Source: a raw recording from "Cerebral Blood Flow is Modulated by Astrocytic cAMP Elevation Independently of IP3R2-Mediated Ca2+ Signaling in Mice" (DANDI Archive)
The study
The authors ask whether raising cAMP in astrocytes, which wrap the brain's blood vessels, changes vessel diameter, and whether this needs calcium release through IP3R2. In test mice, cortical astrocytes carry bPAC, an enzyme that makes cAMP under blue light.

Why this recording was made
It is one of many, from the comparison group for the bPAC mice; what controls received in place of bPAC is not stated. An awake male C57BL/6j mouse, 11 weeks old, gets a 1 s blue-light pulse at 18.9-19.9 s; the even flash then is light leaking into the camera. Somatosensory cortex is seen from above with a one-photon macroscope. Left: fluorescence of Pink Flamindo in astrocytes, brighter as cAMP rises; vessels are dark and single cells are not resolved. Right: smoothed brightness change from the first 18 s, mid-grey for none, black -12%, white +12%. The clip is an excerpt, 0-119.2 s, about 0.8 s per frame, each averaging 4 raw frames. No scale is recorded. Motion and bleaching are uncorrected; these and blood volume also change brightness.

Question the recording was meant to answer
In a control mouse, does the astrocyte cAMP signal or the vessels' appearance change after the blue-light pulse, and if so, when and where?

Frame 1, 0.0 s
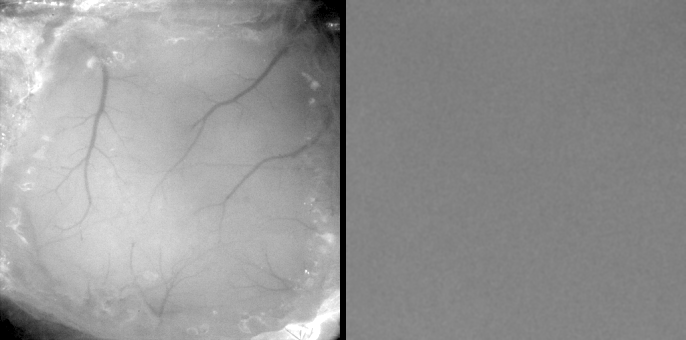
Astrocytes in this awake mouse's somatosensory cortex are at their pre-stimulus baseline. They carry Pink Flamindo, whose fluorescence rises when it binds cAMP, and the diffuse glow across the window is the pooled signal of many cells and their fine processes. Surface vessels cross it as dark, branching trees because blood holds no sensor and haemoglobin absorbs light. The thick trunks enter from the margins and taper inward; they may be largely veins, but one frame without flow cannot separate veins from arteries.

Astrocyte endfeet wrap the brain's vessels. In other work, noradrenaline and other transmitters raise astrocyte cAMP through Gs-coupled receptors and adenylyl cyclase, phosphodiesterases break it down, and arterioles dilate or constrict as their smooth muscle relaxes or contracts. The blue pulse will test whether light itself, or the animal's reaction to it, shifts cAMP or the vessels without bPAC to make cAMP.

The change map is almost uniformly mid-grey, so tissue brightness sits close to its 18 s average, with no local cAMP rise or vessel-shaped change. That does not give the absolute cAMP level, and an awake cortex may still fluctuate with arousal and blood volume before the pulse.

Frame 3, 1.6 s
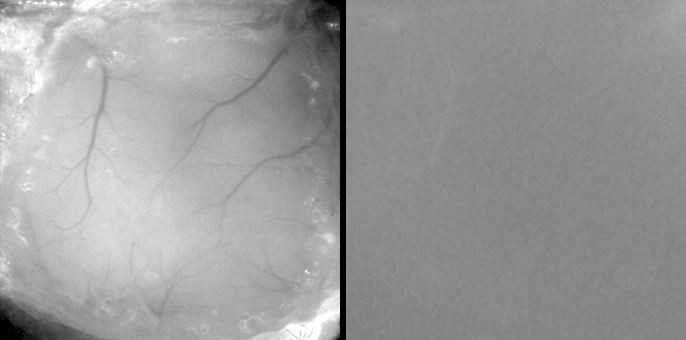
The cortex is still resting, with the blue pulse about 17 s away, but its first spontaneous change appears. Between 0.8 and 1.6 s the tissue brightens very slightly across the window, a little more at the margin where the right-hand vessel trunks enter, and a thin bright line picks out the upper part of the left trunk.

The line could mean that this vessel holds less blood, for example by narrowing, so that it absorbs less light and uncovers sensor-bearing tissue at its wall. A small brain or head movement is at least as likely in an awake mouse: it can shift a dark vessel's edge and brighten the window's margin within one frame. The other trunks show no matching line, and the left trunk's calibre does not visibly change.

A true astrocyte cAMP rise would more probably build over seconds through receptors and cyclase, so this faint step is weak evidence for one. It does show that brightness fluctuates here without blue light.

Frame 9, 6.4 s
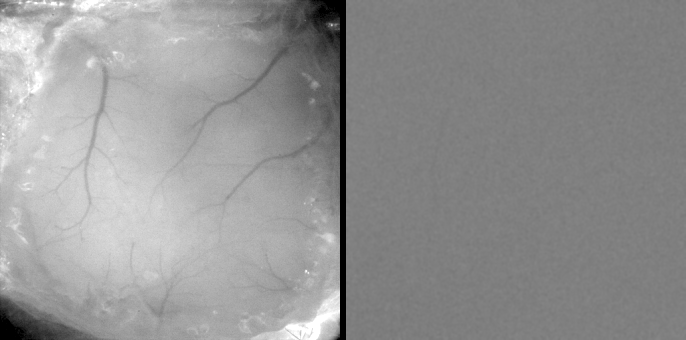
The cortex stays at rest, and its brightness drifts back to the 18 s average without a sustained cAMP event. The bright line along the left trunk is gone by 2.4 s. The rim where the right-hand trunks enter brightens again at 4.0 s and fades by 4.8 s. Such brief, repeated changes at the window's edge fit small movements of the awake animal better than astrocyte cAMP, which would probably need seconds to build and be cleared by phosphodiesterases.

By 6.4 s a very faint dark line lies along the left trunk, the reverse of the earlier one. This vessel might hold slightly more blood, but its calibre does not visibly change, and a small shift of its edge would look the same.

The tissue also dims slightly and almost evenly across the window. Bleaching of Pink Flamindo, a little more absorbing blood or a small fall in cAMP could each do this; the evenness gives no sign of a local astrocyte response.

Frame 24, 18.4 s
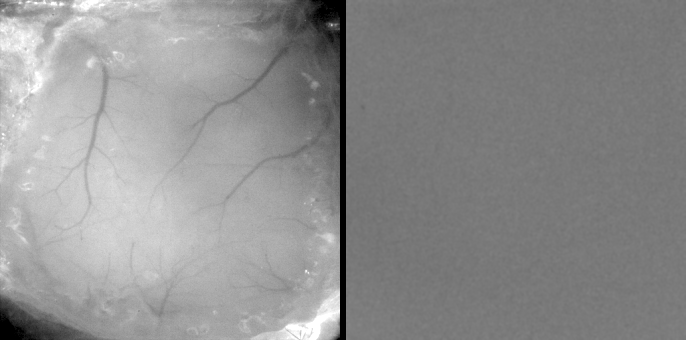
The cortex reaches the end of its baseline with no sustained astrocyte cAMP event and no change in vessel calibre, but its vessels keep fluctuating. The left trunk turns slightly darker than the tissue at 8.0 s, brighter at 11.2 s, darker again at 12.8-13.6 s and brighter at 16.8 s, and the right-hand trunks follow more weakly. Spontaneous swings in the trunks' blood content or oxygenation, of the kind called vasomotion, could do this; small movements of the awake mouse could contribute.

Pink Flamindo fluorescence wavers within about half a percent of its average and shows no steady fall after 8 s: at 17.6 s it stands where it stood at 6.4 s. The half-percent drop in the last 0.8 s before 18.4 s appears equally on the non-brain margin, so it is not an astrocyte change; bleaching would also be slower.

The blue pulse is still about half a second away at 18.4 s. Any response to the light must exceed these fluctuations, in which the trunks brighten by up to about 0.3% relative to the tissue.

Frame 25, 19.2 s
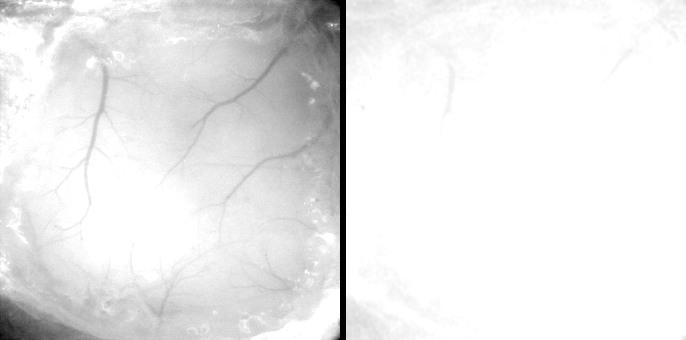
The cortex is now receiving the blue pulse, and its astrocyte cAMP cannot be read while the light is on. Between 18.4 and 19.2 s the whole window brightens at once, beyond the map's +12% limit almost everywhere. The non-brain margins brighten too, and a central patch saturates and hides the fine vessels there. This is the stimulus light leaking into the camera, not Pink Flamindo reporting a cAMP rise, which would probably build over seconds and stay within sensor-bearing tissue.

Parts of the left trunk and one right-hand trunk stand out as less brightened, probably because haemoglobin absorbs blue light strongly and sends less of it back. That does not mean they dilated: where the trunks remain visible, their calibre looks unchanged.

In other work, blue light alone has dilated arterioles in animals without opsins, and a visible flash may arouse an awake mouse, releasing noradrenaline. Either could act here without bPAC, but only frames after 19.9 s can show it.

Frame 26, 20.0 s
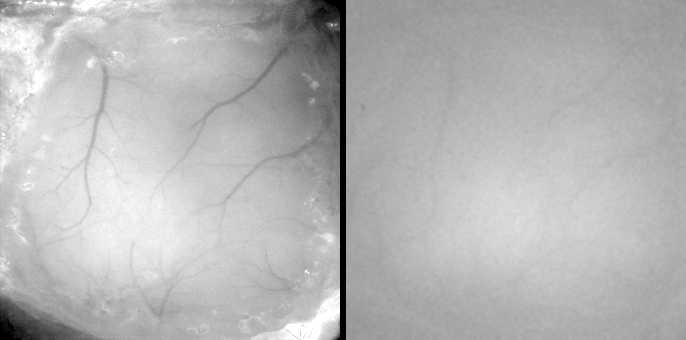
The blue pulse has just ended, and the cortex shows a fading trace of the light, most of it leakage but part of it probably from Pink Flamindo itself. At 20.0 s the tissue is still about 6% above baseline, just over 8% in the central patch that saturated at 19.2 s and 2-5% toward the edges. The non-brain margins are raised too, keeping about 28-30% of their flash, so this frame still includes the pulse's last fraction.

The sensor-bearing tissue keeps more, about 37-41% of its flash, which is 1-2% of brightness beyond what leakage predicts and is largest where the light was strongest. The related mApple-based sensor R-GECO1 brightens after blue light without binding its ligand and recovers with a half-life under a second [PMC3586699], though blue light alone changed Pink Flamindo little in cultured cells [PMC5544736]. A cAMP rise in astrocytes cannot be excluded from one frame, but it should persist or grow over the next seconds.

The left trunk and, more faintly, the right-hand trunks brighten less than the tissue around them, as expected where blood absorbs light. Their calibre looks unchanged, so there is no evidence of dilation.

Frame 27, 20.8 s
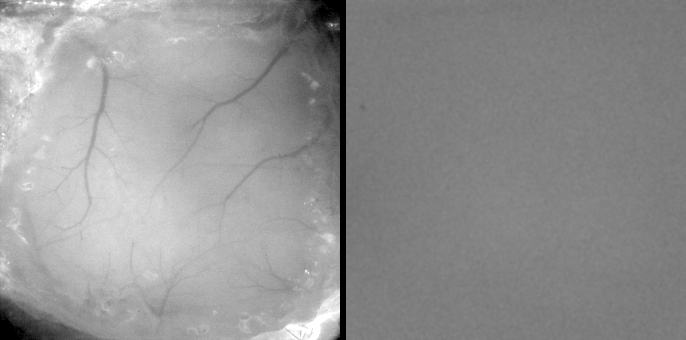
The cortex is nearly back at its resting state within about a second of the pulse, with no lasting astrocyte cAMP rise. The 6% brightening at 20.0 s has fallen to about 0.2% across the tissue by 20.8 s. Phosphodiesterases would probably not clear a real cAMP rise from so many astrocytes that fast, so most of the brightening was leaked light.

A small remainder still has the light's shape: the central patch stays about 0.5% above baseline while the outer parts of the window lie slightly below it, a centre-to-edge difference larger than the preceding baseline fluctuations. The light is off and the non-brain margins have returned to baseline, so leakage does not explain this remainder. Pink Flamindo relaxing from a brief blue-light activation fits best; a very small, short cAMP rise is less likely.

The vessel-shaped traces are gone and the trunks keep their calibre, which supports reading those traces as blood absorbing the light rather than dilation. A slower response through arousal, noradrenaline or smooth-muscle relaxation could still develop over the coming seconds.

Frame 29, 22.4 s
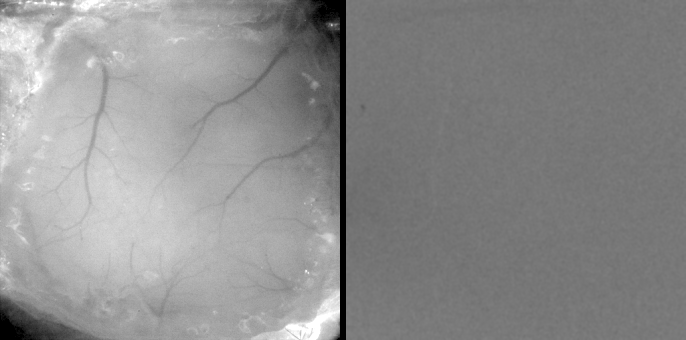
The astrocytes still show no cAMP rise. Instead the last light-shaped trace disappears and the window dims, mostly between 20.8 and 21.6 s and a little more by 22.4 s, ending about 0.9% below the baseline average. The centre falls back level with the edges over the same 1.6 s, a decay fast enough for Pink Flamindo recovering from a brief activation by blue light and faster than astrocytes would probably clear cAMP.

The further dimming below the pre-pulse level is shared by the non-brain margin, so illumination, small movement or bleaching explains it better than astrocyte cAMP. It therefore gives no good evidence of hyperaemia, although a rise in absorbing blood after the flash could begin within seconds in awake cortex.

A very faint bright line now follows the left trunk, meaning that this vessel dims less than its surroundings. A large vessel filling with blood would more likely darken, and no trunk visibly changes calibre. The line is as weak as those before the pulse, so a spontaneous swing in blood content or oxygenation, or a small movement, remains plausible.

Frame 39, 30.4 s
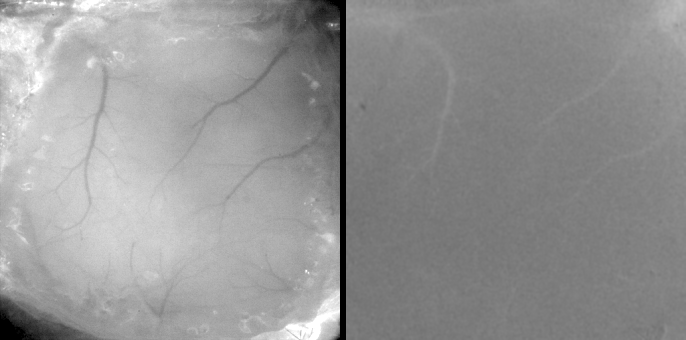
The cortex stays quiet for about 8 s after the pulse, then its large surface vessels change together. The faint line at 22.4 s fades by 24.8 s, so it did not lead into a response. A new change begins faintly at 28.8 s, and by 30.4 s the left trunk and both right-hand trunks have brightened by about 0.3-0.6% relative to the tissue, with the tissue and, most of all, the rim beside the right-hand entry rising too.

Bright bands along trunks of different orientation, without obvious dark partners, argue against a simple sideways shift. The trunks stay as wide as before while they lose contrast, which also argues against plain defocus. They may hold less absorbing blood through narrowing too slight to see, or, if they are veins, carry more oxygenated blood after an arousal-driven rise in flow. A small movement of the mouse probably accompanies this, because the rim and the non-brain margin brighten in the same frames.

The tissue rise of almost one percent is shared by that margin, so it is weak evidence for astrocyte cAMP, and cAMP would not explain the bright trunks. With one trial, the delay does not establish that blue light caused the change.

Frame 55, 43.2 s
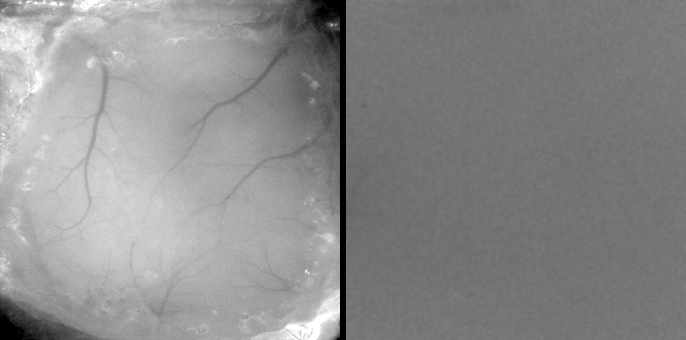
The trunk change first peaks, then reverses, and by 43.2 s the cortex is even and quiet again. It is strongest at 32.0 s, when the left trunk stands about 0.9% above the tissue, its side branches and both right-hand trunks stand out too, and the vessels have lost roughly a tenth of their contrast. The lower right-hand trunk is already faint at 32.8 s, and almost nothing remains at 34.4 s, when the left trunk is slightly dark. A round about half as strong returns at 36.8-37.6 s, again along all three trunks, and is gone by 38.4 s.

The vessels lose contrast without widening, and the thin branches lose less than defocus would take from them if it alone dimmed the trunks this much. This favours a passing fall in the light absorbed by the blood, through lower blood content or higher oxygenation, over blur; movement may still contribute. Smooth muscle need not have changed any trunk's calibre, since none visibly changes.

Pink Flamindo fluorescence ends about one percent below baseline. About half of that appears within the last 0.8 s and the non-brain margin shares it, so it is not an astrocyte response. About 23 s after the pulse there is no sustained cAMP rise.

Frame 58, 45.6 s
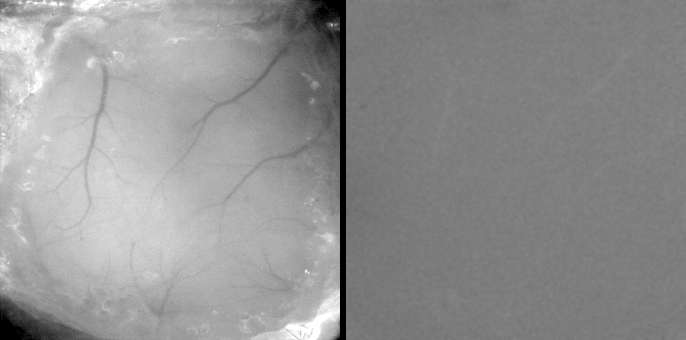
The large surface trunks brighten together again, now along with the cortex around them. A bright line marks the left trunk and, more faintly, both right-hand trunks at 44.0 s; all are strongest at 44.8 s and fading by 45.6 s, without visible calibre change. This third round since the pulse, after those near 32 and 37 s, fits spontaneous swings in blood content or oxygenation, such as slow vasomotion, although brief movement may contribute.

The tissue behaves a little differently: it brightens almost evenly by about one percent and stays up as the trunk lines fade, returning close to the baseline average. The non-brain margin rises with it by about half as much, so part of this is movement or illumination. Less absorbing blood in the small vessels could add the rest by uncovering sensor fluorescence. A modest arousal-driven astrocyte cAMP rise is less likely, because in other work astrocyte cAMP took about 30 s to peak even under sustained noradrenaline release [PMC6981284].

Starting about 24 s after the pulse, this round cannot be tied to the light.

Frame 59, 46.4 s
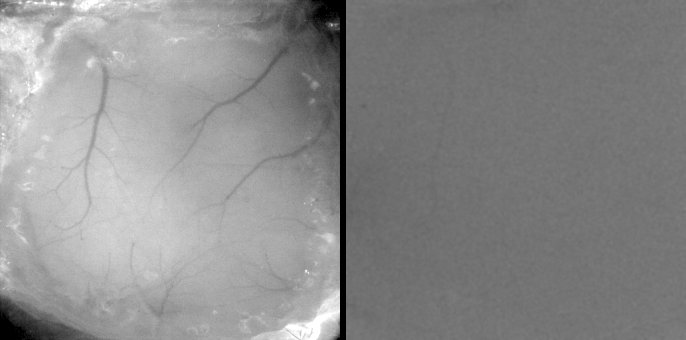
The cortex abruptly loses the brightening it had regained, and its left trunk swings from faintly brighter than the tissue to faintly darker. Between 45.6 and 46.4 s the whole window dims by about one percent, almost evenly, to about 1.1% below the baseline average; the right-hand trunk lines vanish and no calibre change is visible.

Astrocytes would probably not clear cAMP this fast and in step across the cortex. The non-brain margin also dims, by most of the same amount, so a shift in illumination or a small movement of the animal accounts for much of the even fall. This also weakens the reading of the preceding tissue rise as astrocyte cAMP.

The left trunk's reversal is a separate, smaller change of about half a percent relative to its flanks. More absorbing or less oxygenated blood would darken it this way, although less than a second is quick for vasomotion, and movement could add to it. The vessels regain contrast without narrowing, so sharper focus alone does not explain it. More than 26 s after the pulse, this looks like another spontaneous fluctuation, not a light response.

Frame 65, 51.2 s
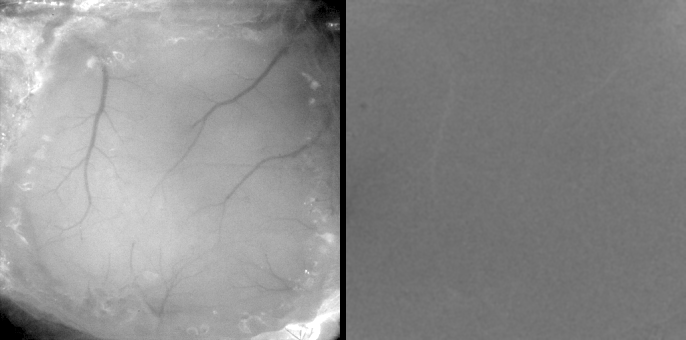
The left trunk swings back from slightly darker than the surrounding cortex to slightly brighter, while the tissue stays low, about 1.2-1.6% below the baseline average. The dark line persists at 47.2 s, has almost gone at 48.0 s, and is replaced from 48.8 s by a faint bright one that holds steadily and strengthens at 51.2 s. The reversal takes about 1.6 s, which suits a spontaneous swing in the vessel's blood content or oxygenation; small movements of the brain could contribute, and the trunk's calibre does not visibly change.

Astrocyte Pink Flamindo fluorescence creeps up by about 0.4% from its lowest point at 47.2 s, in step with the non-brain margin, so it shows no cAMP event of its own.

Only at 51.2 s do the right-hand trunks join in faintly, together with the rim where they enter, which rises by more than one percent within one frame. That step resembles the earlier edge brightenings and fits movement better than astrocyte cAMP. It may open a fourth round of trunk brightening, still weaker than those near 32 and 45 s. More than 30 s after the pulse, nothing in this trial links it to the light.

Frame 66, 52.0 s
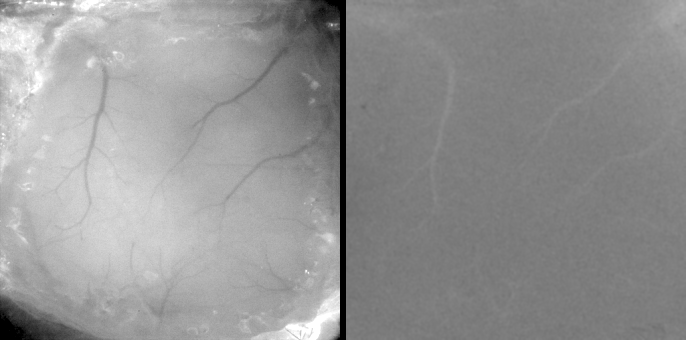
The fourth round of trunk brightening now develops fully, and the cortex brightens with it. Between 51.2 and 52.0 s the tissue rises by about one percent, nearly evenly, back to around the baseline average. The left trunk, one of its side branches and both right-hand trunks stand out above it, and the rim where the right-hand trunks enter rises most, by about two percent.

The tissue step is shared by the non-brain margin and happens within 0.8 s, so movement or illumination probably explains most of it; astrocytes would be unlikely to make cAMP so fast and in step across the window.

The trunks' extra brightening needs something more. Bands running along trunks of different orientation argue against a simple sideways shift, and the trunks keep their width, which argues against defocus. Less absorbing or better-oxygenated blood, perhaps as the mouse moves and its flow changes, would brighten them without altering calibre. In other work, locomotion raises oxygenation of arterial and venous blood in awake mouse cortex [PMC6893036]. Resembling the round at 44-46 s and about 32 s after the pulse, this looks like recurring activity of the awake animal.

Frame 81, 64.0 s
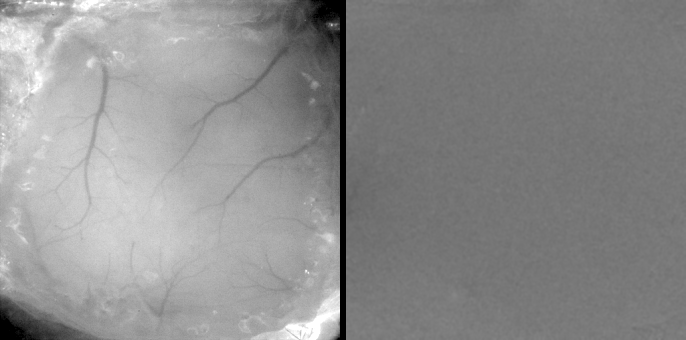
The fourth round of trunk brightening runs its course, and the cortex then settles into its longest quiet spell since the first 8 s after the pulse. The left trunk is brightest at 52.0 s, whereas the two right-hand trunks and the rim where they enter are brighter at 54.4 s, when the lower left trunk is already fading. By 56.0 s the trunk lines are essentially gone, and a barely visible dark trace follows the left trunk at 56.8-57.6 s.

A small movement accompanies the round, because fine marks on the non-brain margin sharpen in the map at 54.4 s and weaken afterwards. Movement or blur alone does not explain the trunks: they lose contrast without widening, and the thin branches lose little more than the thick trunks. Less absorbing or better-oxygenated blood, perhaps as the animal moves, is therefore the better reading. No trunk shows a lasting change in calibre.

The tissue falls with the trunk lines, recovers slightly near 59 s, and then dims slowly to about 0.9% below baseline at 64.0 s; the non-brain margin dims alongside. Some 44 s after the pulse, the astrocytes show no delayed cAMP rise, though bleaching could mask a small one.

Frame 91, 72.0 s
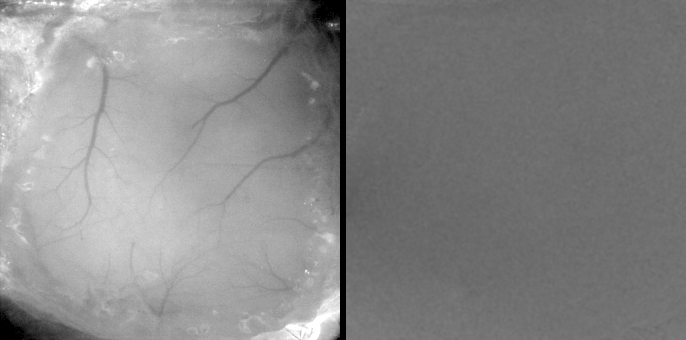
The cortex stays quiet, but the window sinks further, to nearly two percent below baseline at 72.0 s. The fall is uneven in time: the tissue holds until 68.0 s and is dimmer by half a percent at 69.6 s. It is nearly even in space, slightly deeper toward the left margin of the window.

Bleaching probably continues underneath, but the loss of 0.8% over these 8 s is faster than a slow bleach. The non-brain margin next to the cortex dims by most of the same amount over the same seconds, so a shared change, such as illumination drift or a small movement, probably adds to it. A little more absorbing blood in the small vessels or a modest fall in astrocyte cAMP cannot be excluded, but neither would be expected to reach the non-brain margin so fully.

Apart from a faint bright trace along the left trunk at 68.0 s, the trunks change with the tissue and keep their calibre, so there is no sign of dilation. Some 52 s after the pulse, this gradual dimming shows no delayed cAMP rise and cannot be tied to the light.

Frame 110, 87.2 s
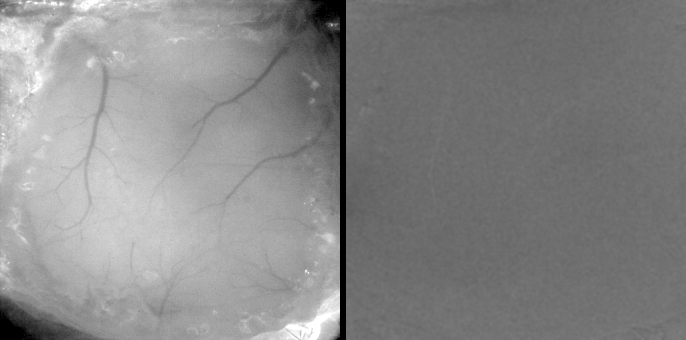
The cortex holds a nearly steady level, with the tissue about 1.7% below baseline at both 72.0 and 87.2 s and still slightly lower toward the left margin. The faster fall before 72.0 s therefore did not continue. The non-brain margin stands at the same level as the tissue, so a slow bleaching or illumination drift that paused is the simplest reading. Astrocyte cAMP need not have changed, though a small rise balancing further bleaching would look equally flat.

The trunks only flicker. A faint bright line follows the left trunk from 72.8 to 76.0 s, is gone by 76.8 s, and is faint again at 80.0 s. At 82.4 s the right-hand trunks show it as clearly as the left; all three do at 84.8 s, and mainly the left and upper right-hand ones at 87.2 s. These traces are weaker than the earlier rounds and fit small swings in blood content or oxygenation, or slight movement. Calibre does not visibly change, so 67 s after the pulse there is no delayed dilation or cAMP response to see.

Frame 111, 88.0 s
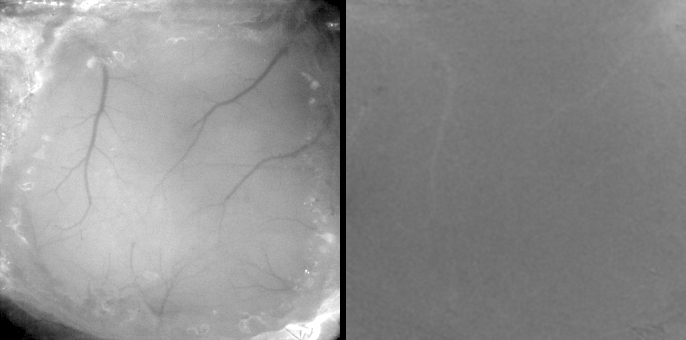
The cortex enters another round of trunk brightening, the fifth since the pulse, after about 30 s with only weak flickers. Between 87.2 and 88.0 s the tissue rises by about 0.7%, nearly evenly, and stays about one percent below baseline, while the rim where the upper right-hand trunk enters rises by about three percent. The left trunk's line strengthens and the upper right-hand trunk's does so slightly, while the lower right-hand trunk shows almost none. Calibre does not visibly change.

The rim maximum, the step within 0.8 s and an even larger rise on the adjoining non-brain margin point to movement of the animal for the general brightening. Astrocytes would probably not raise cAMP so quickly across the whole window, nor would they brighten the non-brain margin.

The trunks lose contrast without widening, so less absorbing or better-oxygenated blood probably contributes to their lines, possibly as the animal becomes active. About 68 s after the pulse, this fits the recurring pattern of the awake animal, not a light response.

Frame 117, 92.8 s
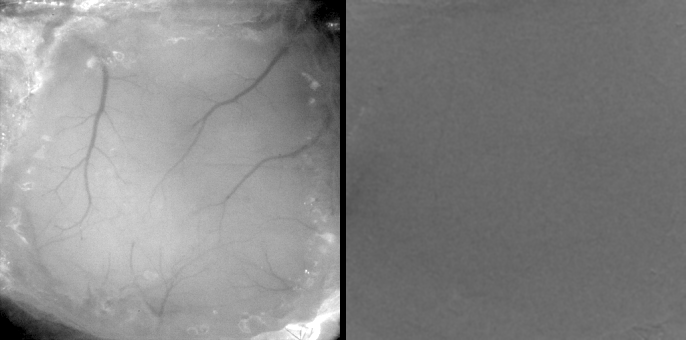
The fifth round of trunk brightening runs its course in about 5 s, and the cortex returns to its dimmer resting level. The left trunk is brightest at 88.8-89.6 s, is faint by 91.2 s and gone by 92.0 s. The right-hand trunks lag: the lower one, nearly silent at 88.0 s, joins at 88.8 s, both are clear at 89.6-90.4 s, and the upper one lingers faintly to 92.0 s.

This gradual, staggered course resembles the round near 52-54 s, where the left trunk also led. One abrupt movement would probably change all trunks together, so a swing in blood content or oxygenation that passes through the vessel trees at slightly different times fits better. The trunks do not widen as they lose contrast, which argues against defocus. Movement probably accompanies the round, because the rim brightening rises and fades with it. No trunk visibly changes calibre.

The tissue falls nearly evenly to about 2.1% below baseline, slightly under its level before the round, and the non-brain margin falls with it. Some 73 s after the pulse, there is no lasting cAMP rise.

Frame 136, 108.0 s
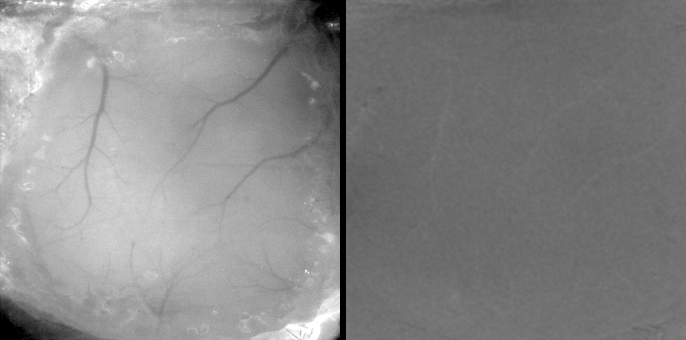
The cortex stays near its dimmer resting level, but one strong round of trunk brightening interrupts it. The left trunk begins to brighten at 94.4-95.2 s and peaks at 96.8 s, about 0.8% above its flanks and nearly as strong as at 32 s, with its side branches and, less strongly, both right-hand trunks. It fades by 99.2 s. Weaker lines follow along the left trunk at 101.6 s and along all three trunks at 103.2-104.0 s; they nearly vanish by 105.6-107.2 s and return faintly at 108.0 s.

Unlike most earlier rounds, this one comes with almost no rise at the rim where the right-hand trunks enter, and the large trunks keep their width. That makes movement or defocus a poor explanation and favours a spontaneous swing in the trunks' blood content or oxygenation.

The tissue wavers between about 1.5 and 2.3% below baseline and is lowest toward the left margin, with the non-brain margin at much the same level, so a slow bleaching or illumination drift probably explains the offset. About 88 s after the pulse, neither a delayed cAMP rise nor lasting dilation is visible.

